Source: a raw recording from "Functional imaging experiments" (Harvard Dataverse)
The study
Two-photon imaging of one mushroom body output neuron type (MBON03, MBON04 or MBON22) in 27 tethered flies, each recorded in five 5-min trials: alone, before, during, and 1 h and 2 h after a second fly enters. Each fly's alone trial is its control.

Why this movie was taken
It is trial 3 of 5, with the second fly just let into the arena. The subject is a head-fixed adult female Drosophila on an air-supported ball, single-housed (inferred from the label "iso"). MBON03 (MBON-beta'2mp) neurites express GCaMP6s and tdTomato. Single plane, three panels: top green, GCaMP6s (calcium); middle, GCaMP6s dF/F, black (0 or less) through purple and orange to pale yellow (2 or more), F0 being each pixel's 20th percentile; bottom magenta, tdTomato, calcium-insensitive. 300 frames, 1.00 s apart, each the mean of 8 raw frames; 0.311 µm/pixel; orientation unknown. Rigidly aligned on tdTomato, smoothed, exposed edges filled by reflection. Focal drift, deformation and bleaching are uncorrected, so changes shared with tdTomato may not be calcium. In the last frame the magenta pattern is offset sideways from the green; the record does not explain this. The authors excluded the first minute (possible laser-onset effect). No timed stimulus; walking and encounters are not shown.

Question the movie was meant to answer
Does MBON03 calcium vary after a second fly is let in, where and when, and is any change distinct from tdTomato?

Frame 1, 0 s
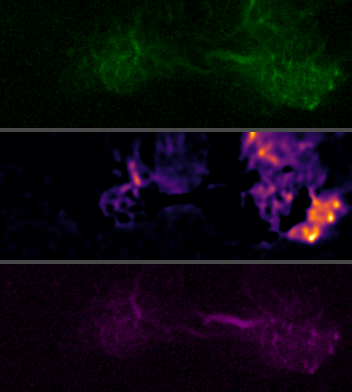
MBON03 carries the output of the mushroom body's β'2 medial and posterior zones. From other work, its dendrites there pool input from Kenyon cells, sparse-firing neurons that encode odours and other cues; dopaminergic neurons adjust those synapses, and its glutamatergic axon reaches dorsal brain areas on both sides, where it can bias approach or avoidance. When it depolarises, calcium enters through voltage-gated channels and GCaMP6s brightens over about a second, so each frame reports recent activity rather than single spikes. The trial asks whether a newly arrived fly changes that activity.

Here the plane cuts two meshworks of fine neurites, probably one per hemisphere, with thick fibres running between them that may be commissural axons. Which parts are dendrite or axon terminal cannot be settled. GCaMP6s dF/F is uneven: highest along the outer edge of the larger arbor, moderate in its neurites above, and low in most of the smaller arbor and the connecting fibres. Raised calcium is possible, but tdTomato marks the same beaded outer edge, so those neurites may simply lie in better focus now than in the baseline frames. The upper neurites are faint in tdTomato, making them better calcium candidates, although laser onset could contribute. A social response cannot be read from this one frame.

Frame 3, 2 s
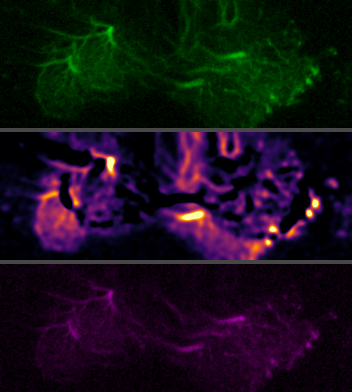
The brain has probably shifted through the focal plane, so a different slice of MBON03 is now being sampled. The change begins modestly at 1 s and is abrupt by 2 s: the smaller arbor resolves into two rounded tufts, each supplied by a branching trunk, and separate thick fibres appear between the arbors. tdTomato shows the same trunks, fibres and beaded outer varicosities, and a neuron cannot build such branches in a second. Fly movement or brain pulsation could cause the shift.

The highest dF/F, in one connecting fibre, a trunk and the outer beads, therefore mostly marks neurites absent from those pixels in baseline frames; some added calcium cannot be excluded. The twigs fanning from the trunks look dendritic, perhaps serving different parts of β'2.

Near the midline, upright fibres and a loop are clear in the GCaMP6s channel but almost missing from tdTomato. Calcium, unequal expression or tracheal autofluorescence could explain them. The earlier upper-neurite candidate weakens, as its pattern vanished with the slice.

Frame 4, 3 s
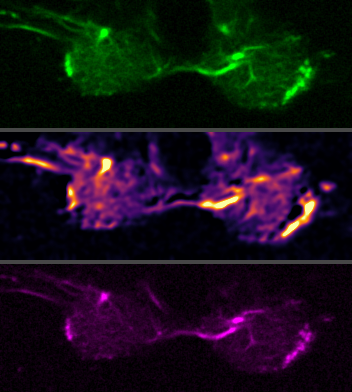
The brain has probably moved through focus again, exposing another depth of MBON03. One continuous fibre now joins the two arbors, which strengthens the commissural-axon reading, while other fibres leave the smaller arbor laterally. That arbor's two tufts have given way to a single rounded meshwork nearly matching its partner, so the earlier "smaller" label probably reflected an uneven cut through a roughly symmetrical pair. Both now carry beaded varicosities on their outer edges, perhaps sites of synaptic contact.

The strongest GCaMP6s dF/F follows the connecting fibre, the lateral fibres and these varicosities, all of which tdTomato also shows. Dark gaps beside the larger arbor's bright edge further suggest displaced neurites rather than a calcium surge. Moderate dF/F across both fine meshworks could include a calcium rise, but tdTomato is too dim there to exclude refocusing.

The midline loop has gone; near its former place a GCaMP6s spot has little tdTomato counterpart. This remains ambiguous, since an oblique midline fibre shows the opposite imbalance. No response to the other fly can be separated from movement.

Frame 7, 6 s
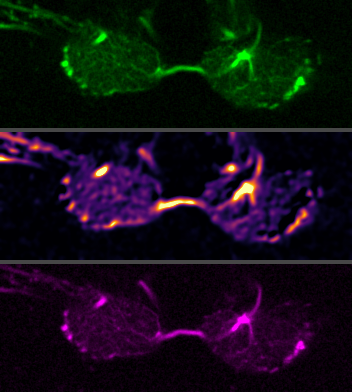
MBON03's fine meshworks are probably losing calcium while the brain stays nearly still. From 3 to 5 s the same fibres, trunks and outer varicosities remain in the plane, yet GCaMP6s dF/F sinks in both arbors, from about 0.6 to 0.4 in the one with lateral fibres and from 0.5 to 0.35 in its partner. Averaged over each meshwork, GCaMP6s falls 16% and 12% while tdTomato falls only about 4%, so slow focal drift and bleaching explain a small part. Such a bilateral decline over seconds would suit falling input from Kenyon cells or a fading laser-onset response.

Between 5 and 6 s the brain probably jumps in depth again. In one arbor a thick branch point appears, giving off an upright fibre and short trunks, and the middle of the connecting fibre brightens. tdTomato gains the same structures, so their high dF/F mainly reports newly focused neurites.

The midline GCaMP6s spot dims before the jump and returns with it, still nearly lacking tdTomato; that timing favours a depth-dependent source over a calcium event. No response to the other fly can be identified.

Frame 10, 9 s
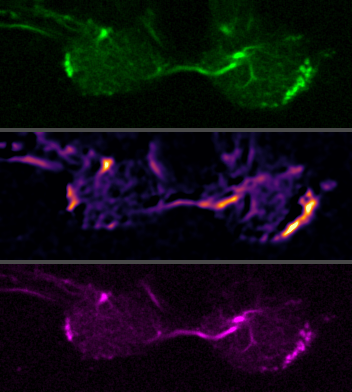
MBON03's meshworks go on losing calcium, although the brain makes another probable focal jump first. Between 6 and 7 s, GCaMP6s and tdTomato change together: the upright fibre fades, a downward fork sharpens, and the connecting fibre becomes continuous with a trunk inside one arbor. That continuity suggests the crossing fibre joins an arbor's main branches, so it could be a primary neurite as well as a commissural axon; in other work this neuron's dendrites lie in the β'2mp zone contralateral to its cell body, which requires such a crossing (PMC4273437).

From 7 to 9 s the same branches stay in the plane, yet GCaMP6s falls about 12% and 8% in the two meshworks while their tdTomato holds steady, which favours calcium being cleared after earlier activity, perhaps a decaying laser-onset response. The connecting fibre is weaker evidence: it loses about a third of its GCaMP6s signal but more than a quarter of its tdTomato, so most of its fading is focus. One arbor's outer varicosities stay high, but tdTomato marks them too, and the dark gap beside them again suggests displacement.

The midline GCaMP6s spot weakens at the jump, supporting a depth-dependent source. No rise attributable to the other fly is evident.

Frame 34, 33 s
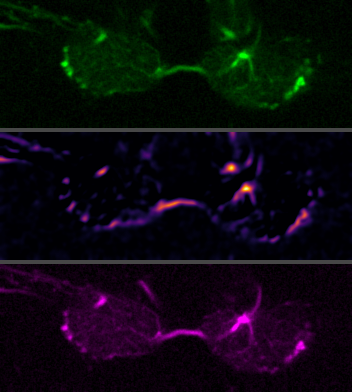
MBON03's calcium fluctuates on top of its fading early signal, then drops to the lowest level so far. GCaMP6s dF/F in the lateral-fibre arbor falls from 0.21 at 9 s to 0.12 by 11 s, returns to about 0.22 at 13 to 15 s and sags again by 21 s. Around 29 s both arbors are back near their 9 s level, about 0.20 and 0.18, for some five seconds before falling to 0.03 and 0.04 by 33 s. During that last fall GCaMP6s drops 26% and 21% but tdTomato only 6% and 3%, and the twigs remain visible, so the neurites have not simply left the plane. Fluctuating Kenyon-cell drive over a fading laser-onset response would suit these modest rebounds; small depth changes contribute to them.

By 33 s the connecting fibre has lost its continuity with the trunk inside one arbor, an upright fibre rises from the branch point, and the outer varicosities thin, all in tdTomato too. The neurites also still lie about 0.9 µm sideways of their baseline position, so the hottest edges and dark gaps mainly mark displacement.

The midline GCaMP6s spot stays bright as the meshworks fall, so it does not follow their activity. No rise can be attributed to the other fly.

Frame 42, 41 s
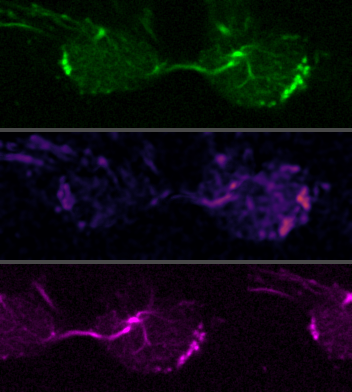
MBON03 probably raises its calcium within two seconds, mostly in the larger arbor, the best candidate rise so far. From 33 to 39 s both fine meshworks stay near baseline while the brain moves to another depth and back: the trunk joins the connecting fibre at 34 to 36 s, then the upright fibre returns. At 40 s GCaMP6s dF/F spreads through the larger arbor's meshwork and reaches about 0.24 by 41 s, against 0.11 in its partner. The branches at 41 s closely resemble those at 36 s, when that meshwork was dark. GCaMP6s there is now a third brighter, while tdTomato is within 2%, so depth explains the rise poorly. Local Kenyon-cell or dopaminergic input could produce such unequal activity.

The image also shifts at 39 s, when tdTomato jumps sideways and wraps around, one frame blending both positions. Both meshworks are at their lowest in that frame and the rise follows a second later, so the two are close in time but not the same event. The GCaMP6s image steps about 0.9 µm in that second, onto its baseline position. This is why the outer varicosities' dF/F drops from its 36 s peak although they remain bright. A response to the other fly remains unproven.

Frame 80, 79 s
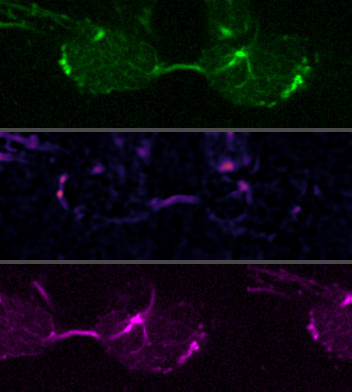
MBON03 probably has two calcium rises in both arbors, the second as the excluded minute ends. By 47 s GCaMP6s dF/F fills both meshworks, and by 54 s it is much lower, although the branches again match 41 s. Shared Kenyon-cell or dopaminergic input could drive such a bilateral rise. tdTomato stays displaced after the signal falls, so the misalignment alone does not explain it.

A stronger rise follows. Both meshworks are near baseline at 59 s, jump at 60 s and peak near 0.27 and 0.29 at 61 to 62 s. The brain changes depth in the same second and tdTomato brightens too, by 19% in the larger arbor, so the onset is partly refocusing. The decay is clearer: the branches match at 64 and 69 s, while GCaMP6s falls 26% and 19% and tdTomato 7% or less. Clearance of a real calcium load after input waned would fit. A weaker rise near 75 s is mostly in the arbor with lateral fibres; the smaller patches at 72 to 73 s lie at the 60 s depth and mainly mark focus.

At 79 s both meshworks are near baseline while the midline GCaMP6s spot is bright, again behaving independently. Nothing ties either rise to the other fly.

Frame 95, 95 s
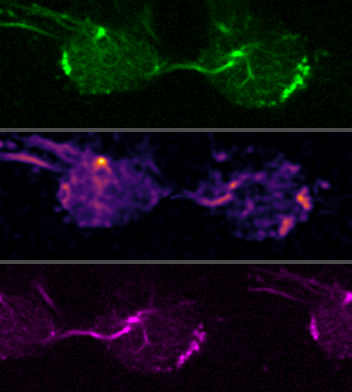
MBON03 probably raises its calcium in both arbors by 95 s, stronger in the arbor with lateral fibres than any rise since the first seconds. Both meshworks are near baseline at 82 s, flicker weakly at 86 s, are faint again at 92 s and then brighten within about three seconds. Near 84 s the connecting fibre already ran into the trunk much as it does at 95 s, yet the meshworks were mostly dark. Between those two moments GCaMP6s climbs about 60% in the arbor with lateral fibres and 23% in its partner, while tdTomato changes by 5% or less. Depth alone therefore explains the rise poorly.

The rise is more continuous in the arbor with lateral fibres and reaches those fibres too, as a depolarisation shared by dendrites and main branches might produce. Summed Kenyon-cell input could drive it. In the other arbor, the trunk and outer varicosities were partly raised at 84 s, so focus contributes there.

The midline spot dims as the meshworks rise, again behaving independently; its brightness at 84 s suggests the two depths are not identical. Without encounter timing, walking, odour or spontaneous activity could equally account for the rise.

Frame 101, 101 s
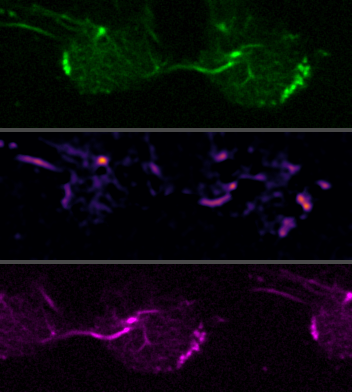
MBON03's calcium rise ends here, as expected if its summed input fell away and the neurites cleared the calcium that had entered. GCaMP6s dF/F in both meshworks sinks from 95 s, is much weaker by 97 s and close to baseline by 100 to 101 s. Indicator decay adds to this several-second tail, so the underlying drive probably stopped sooner.

The brain shifts depth around 97 to 99 s, but by 100 s the lateral-fibre junction, connecting fibre and outer varicosities closely match 96 s. The tdTomato twigs remain visible, so MBON03 has not simply left the plane. This near-matched comparison supports a real, transient calcium event in both arbors.

The junction stays bright after its meshwork falls, and tdTomato marks it too, so its 95 s peak was partly focus rather than depolarisation. The midline spot strengthens as the meshworks dim, again behaving independently. What triggered the event, including the other fly, remains unknown.

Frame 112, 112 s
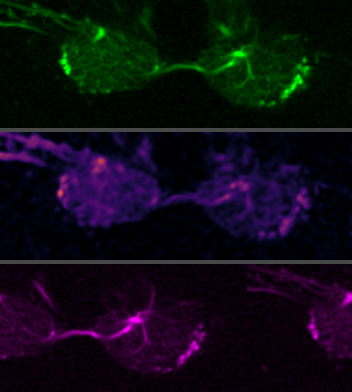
MBON03 starts another bilateral calcium rise, and this one can be separated from brain movement. The brain moves among several depths: the upright fibre is prominent at 104 to 105 s, the trunk is split at 101, 107 and 108 s, and an intermediate slice appears at 102 s and again at 110 to 112 s. At 102 s both meshworks are near baseline. By 110 s GCaMP6s dF/F fills the arbor with lateral fibres, at about 0.20 against 0.08 in its partner; by 112 s they reach about 0.32 and 0.22. Between the matched slices at 102 and 112 s GCaMP6s rises about 40% in each meshwork, and tdTomato only about 7%.

The lateral and connecting fibres also gain GCaMP6s relative to tdTomato, suggesting that depolarisation reaches main branches as well as fine twigs. Shared Kenyon-cell input is a probable drive; the partner's start, about a second later, could reflect unequal input or simply a slower crossing of the visible range.

The midline spot brightens with the split trunk and fades in the other slices, so its apparent independence from the meshworks is better explained by focus. No encounter timing links this rise to the other fly.

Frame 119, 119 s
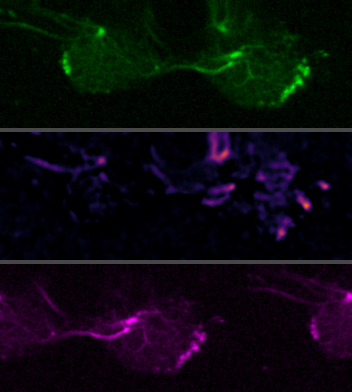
MBON03's newest calcium rise ends here: it was already at or near its peak at 112 s, and the neurites then return to baseline over about six seconds. GCaMP6s dF/F in both meshworks slips at 113 s, is lower at 115 s, patchy by 117 s and almost gone by 118 s. The upright fibre, branch point and connecting fibre at 118 s closely match 113 s, and tdTomato barely changes. A second depth gives a similar answer, since the meshwork of the arbor with lateral fibres is clearly raised at 114 s but mostly dark at 119 s, though that match is looser. Together these pairs strengthen the case for a real, transient event. Probably Kenyon-cell drive waned and calcium was pumped out, with slow GCaMP6s decay prolonging the tail.

What stays bright at 119 s, the split trunk, outer varicosities and midline fibres, fits refocusing: similar patches appeared at 114 s, and tdTomato shows the trunk and varicosities. Patchy signal in the partner arbor is ambiguous. The event's trigger remains unknown.

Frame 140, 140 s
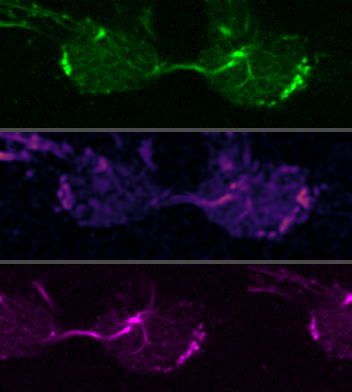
MBON03 probably begins another strong calcium rise, filling both arbors within about three seconds. Both meshworks are near baseline at 123 s, rise slightly for about five seconds around 127 to 131 s, to roughly 0.13 and 0.15, and are dark again at 133 s. By 140 s GCaMP6s dF/F spreads through both, although the upright fibre, branch point and connecting fibre resemble those at 133 s. GCaMP6s is up 22% in the arbor with lateral fibres and 37% in its partner, against 4% or less for tdTomato, so depth alone explains the change poorly.

This time the arbor without lateral fibres is stronger, about 0.26 against 0.19, the reverse of 112 s. Kenyon-cell input could be differently balanced between the two sides, but a different slice could also tilt the ratio. The lateral fibres brighten too, perhaps as depolarisation reaches main branches, though they also shift with focus.

The partner arbor's patchy signal, ambiguous at 119 s, returns at 126 and 137 s with the same split trunk, so it mostly reflects depth. Nothing here ties the rise to the other fly.

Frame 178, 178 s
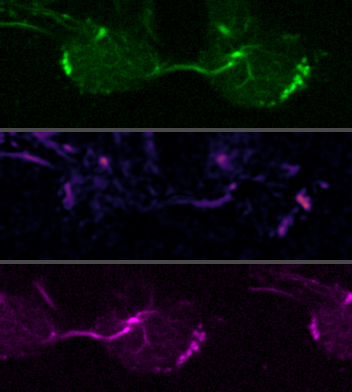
MBON03 fires off a run of three bilateral calcium rises about ten seconds apart, the most active stretch after the excluded minute. The first, begun by 140 s, peaks in the lateral-fibre arbor at 142 s and is near baseline by 145 s. The second starts at 147 s and peaks at 148 s, with GCaMP6s dF/F near 0.39 in the arbor with lateral fibres, matching its 95 s peak, and 0.21 in its partner; it subsides by 154 s. The third fills both arbors from 160 to 164 s, near 0.33 and 0.28, and is gone by 167 s. Slices match across the falls: from 161 back to 154 s GCaMP6s differs by about 24% and 21% and tdTomato by 6% and 9%, and from 164 to 167 s it falls 23% and 15% while tdTomato drops 4% or less. Repeated bursts of Kenyon-cell drive, each followed by calcium clearance, would suit this.

The lateral fibres and their junction brighten with the second and third rises, so depolarisation probably reaches main branches. The connecting fibre stays raised as the meshworks dim, so its dF/F owes more to focus, and the hot branch point near 165 s accompanies a focal jump.

From 168 to 178 s a weaker signal, at most about 0.17, flickers in both arbors. No link to the other fly is evident.

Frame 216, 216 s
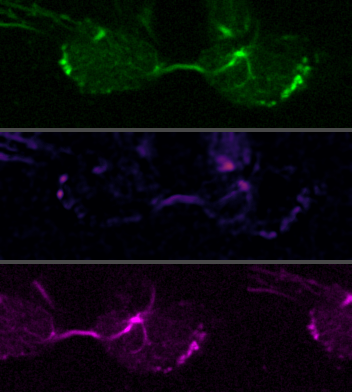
MBON03 keeps a low, fluctuating calcium signal in both arbors, falls to a clear minimum, then rises again. From 179 to 198 s GCaMP6s dF/F wavers between about 0.04 and 0.18; the arbor with lateral fibres is higher at 179 to 180 s, its partner slightly higher afterwards, and neither is silent. By 203 s both are at zero. The branches at 197 and 203 s match closely, yet GCaMP6s falls by about 30% in each arbor while tdTomato falls 5% or less, so depth explains this fall poorly. The connecting fibre, lateral fibres and outer varicosities dim too, relative to their tdTomato, suggesting that calcium changes reach main branches and varicosities.

A brief rise follows, starting by 207 s and peaking at 208 to 209 s, about 0.15 in the arbor with lateral fibres and 0.25 in its partner. Against the matched slice at 203 s GCaMP6s gains about 54% in both, so the real balance is more even than dF/F suggests. Recurring Kenyon-cell drive, shared by both sides, is a probable cause, and clearance within seconds would allow such repeats. By 216 s both are low, though the slice has shifted since the peak. None of this can be tied to the other fly.

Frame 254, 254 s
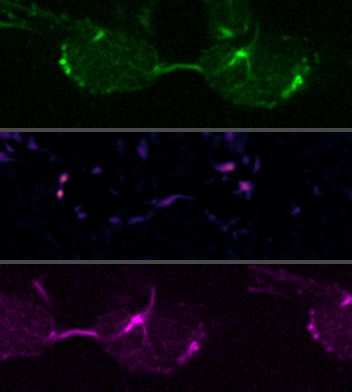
MBON03 has two modest calcium rises here, both stronger in the arbor without lateral fibres, separated by near-silence. Around 225 to 226 s GCaMP6s dF/F reaches about 0.23 in that arbor and 0.13 in its partner. By 232 s both are at zero: between matched slices at 226 and 232 s GCaMP6s falls 27% in each arbor and tdTomato 6% to 9%. From 232 to 237 s both meshworks stay dark while the brain passes through several depths, so calcium is probably low whichever slice is sampled. At 238 to 240 s the arbor without lateral fibres brightens alone, to about 0.16, then fades by 242 s. Unequal Kenyon-cell or dopaminergic input could produce such a one-sided rise, although the partner's GCaMP6s also gains some signal below the threshold of the dF/F display.

Both arbors are again near zero by 244 to 248 s and at 254 s, apart from a weak flicker around 250 s. The connecting fibre's dF/F has fallen since 229 s while its tdTomato stays bright, supporting a loss of calcium in a main branch. The branch point, midline spot and lateral-fibre arbor's outer varicosities look bright at 254 s without their meshworks, so they mainly follow depth there. No sustained response to the other fly is evident.

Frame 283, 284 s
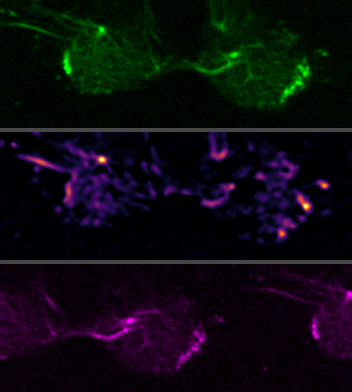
MBON03 has a modest calcium rise in both arbors, then a quiet spell, and begins a stronger rise by 284 s. The meshworks are near baseline from 254 to 258 s, rise from 260 s and reach about 0.15 in each arbor at 266 to 267 s before dropping by 269 s. The upright fibre and branch point at 267 s closely match 278 s, when both meshworks are dark, yet GCaMP6s is 23% and 28% lower then and tdTomato only about 4%. This small event therefore probably reflects calcium, as a weaker bout of Kenyon-cell drive might produce. A fainter flicker near 272 to 273 s is too small to separate from movement.

At 284 s dF/F climbs to about 0.20 in the arbor with lateral fibres and 0.14 in its partner, while the upright fibre is gone and the trunk has split in tdTomato too. The partner arbor's patchy outer half and bright varicosities resemble those at 259 s and earlier split-trunk frames, so they mostly reflect depth. The lateral-fibre arbor, though, is much fuller than at 259 s or 119 s, with its tdTomato nearly unchanged. Renewed Kenyon-cell drive could explain this. The midline fibres follow depth, and no response to the other fly is established.

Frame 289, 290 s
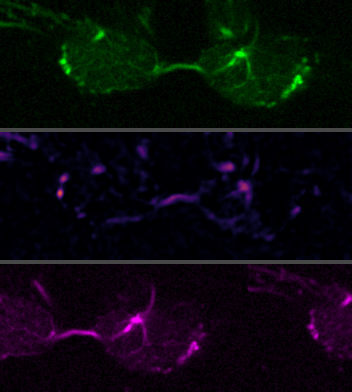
MBON03 completes one more brief calcium rise in both arbors, the strongest bilateral one since about 162 s. GCaMP6s dF/F fills both fine meshworks by 285 to 286 s, near 0.27 and 0.24 at their peaks, then drops by 288 s, is faint at 289 s and reaches near baseline by 290 s. The brain alternates between two depths, but at 286 and 290 s the upright fibre, branch point and connecting fibre match closely; GCaMP6s falls about 25% in each meshwork and tdTomato 5% or less, so focus explains little of this fall. Kenyon-cell drive shared by both sides probably stopped by about 286 s, leaving calcium clearance and slow GCaMP6s decay. My reading at 284 s looks too one-sided, because the partner arbor was probably joining the rise beneath its depth-related patches.

The paired outer varicosities, branch point and connecting fibre dim less than the meshworks, so focus contributes to what remains, although they too lose some GCaMP6s relative to tdTomato. The midline spot strengthens at 289 to 290 s, hinting at slight residual drift. The trigger is still unknown, and nothing ties this rise to the other fly.

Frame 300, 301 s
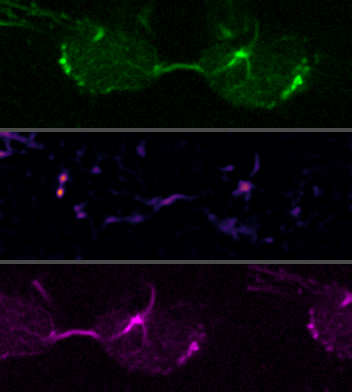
MBON03 ends the trial with little calcium signal in either fine meshwork, after one weak, one-sided flicker. At 297 s GCaMP6s dF/F reaches about 0.15 in the arbor without lateral fibres while its partner stays low. By 299 s it has mostly gone, and by 301 s only a lower patch remains, although the upright fibre and branch point match and tdTomato barely changes. Unequal Kenyon-cell drive could explain this, but it is too weak and brief to carry much weight. The patches at 294 s accompany a split trunk in tdTomato, so they mark a focal jump. The persistent outer varicosities and branch point probably reflect focus too.

Across the trial, calcium probably does vary separately from tdTomato, as recurrent rises lasting seconds, clearest in both arbors around 95, 112, 140, 148, 162 and 285 s, with smaller ones near 209, 225 and 267 s. No sustained shift appears. Linking them to the other fly needs encounter and walking records, and comparison with this fly's alone trial, since recurrent rises alone do not indicate a social response.

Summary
MBON03 pools Kenyon-cell input in β'2mp. From other work, dopaminergic neurons adjust those synapses, its dendrites lie contralateral to the cell body with axons on both sides (PMC4273437), and activating the glutamatergic group it belongs to drives avoidance while blocking it favours approach (PMC4416108). When it depolarises, calcium enters and GCaMP6s brightens, lagging by about a second.

In the first 6 s the brain shifted through focus, exposing two roughly symmetrical meshworks of fine neurites, beaded outer varicosities and a connecting fibre. Calcium fell by 33 s with small rebounds, perhaps from a laser-onset response; this fly's alone, waiting-room and 1 h trials begin with a similar decline. It rose in both arbors around 47 s and 60 to 65 s. Clear rises then peaked near 95, 112, 140, 148, 162 and 285 s, most of them back near baseline within about six seconds. Smaller ones came near 75, 129, 195, 209, 225, 238 (one-sided) and 267 s. The trial ended near baseline. Shared, fluctuating Kenyon-cell drive is a probable cause, but this movie does not show it.

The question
Partly. Calcium varies in both meshworks of MBON03 as brief recurrent rises, without a sustained shift. The best evidence comes from frames with matching branches: GCaMP6s rises 62% and 23% in the two arbors from 84 to 95 s, falls 22% and 14% from 113 to 118 s, rises 54% in both from 203 to 209 s and falls 25% in both from 286 to 290 s, while tdTomato changes by 7% or less. Relative to tdTomato, the lateral fibres, outer varicosities and branch point follow the meshworks, and the connecting fibre does so more weakly, so calcium probably reaches main branches; their raw dF/F also carries focus. The midline spot does not follow, as expected of an unrelated source. tdTomato sits displaced from 39 s onward, so it was compared by pattern after shifting it back.

The movie does not show that the other fly caused any rise. This fly also makes rises of comparable or larger size when alone, so nothing here stands out as social; encounter and walking records, and more flies, would be needed.

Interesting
First, the two arbors usually rise together (correlation about 0.8 after slow drift is removed) but with changing balance: the arbor with lateral fibres was stronger at 95 and 148 s, its partner at 140, 225 and 238 s. Inputs may differ between sides. Confidence is low to moderate, because tilt could contribute and bleaching makes late dF/F understate the arbor with lateral fibres. Fast volumetric imaging with realigned tdTomato, alongside turning records, would test it.

Second, the brain shifts repeatedly between recurring depths, with a weak tendency to return about every 12 s, yet the meshworks' GCaMP6s relative to tdTomato shows no relation to depth. Repeated muscle contraction, such as during proboscis or leg movement, might push it. I am confident of the movement but not its cause. Synchronised video of the fly would test it.

Third, a midline spot is bright in GCaMP6s but almost absent in tdTomato, while an oblique midline fibre shows the reverse. The spot follows depth and ignores the meshworks' rises. Unequal expression or tracheal autofluorescence could explain this. The mismatch is clear, its source is not; flies lacking GCaMP6s, and antibody staining for both proteins, would help.

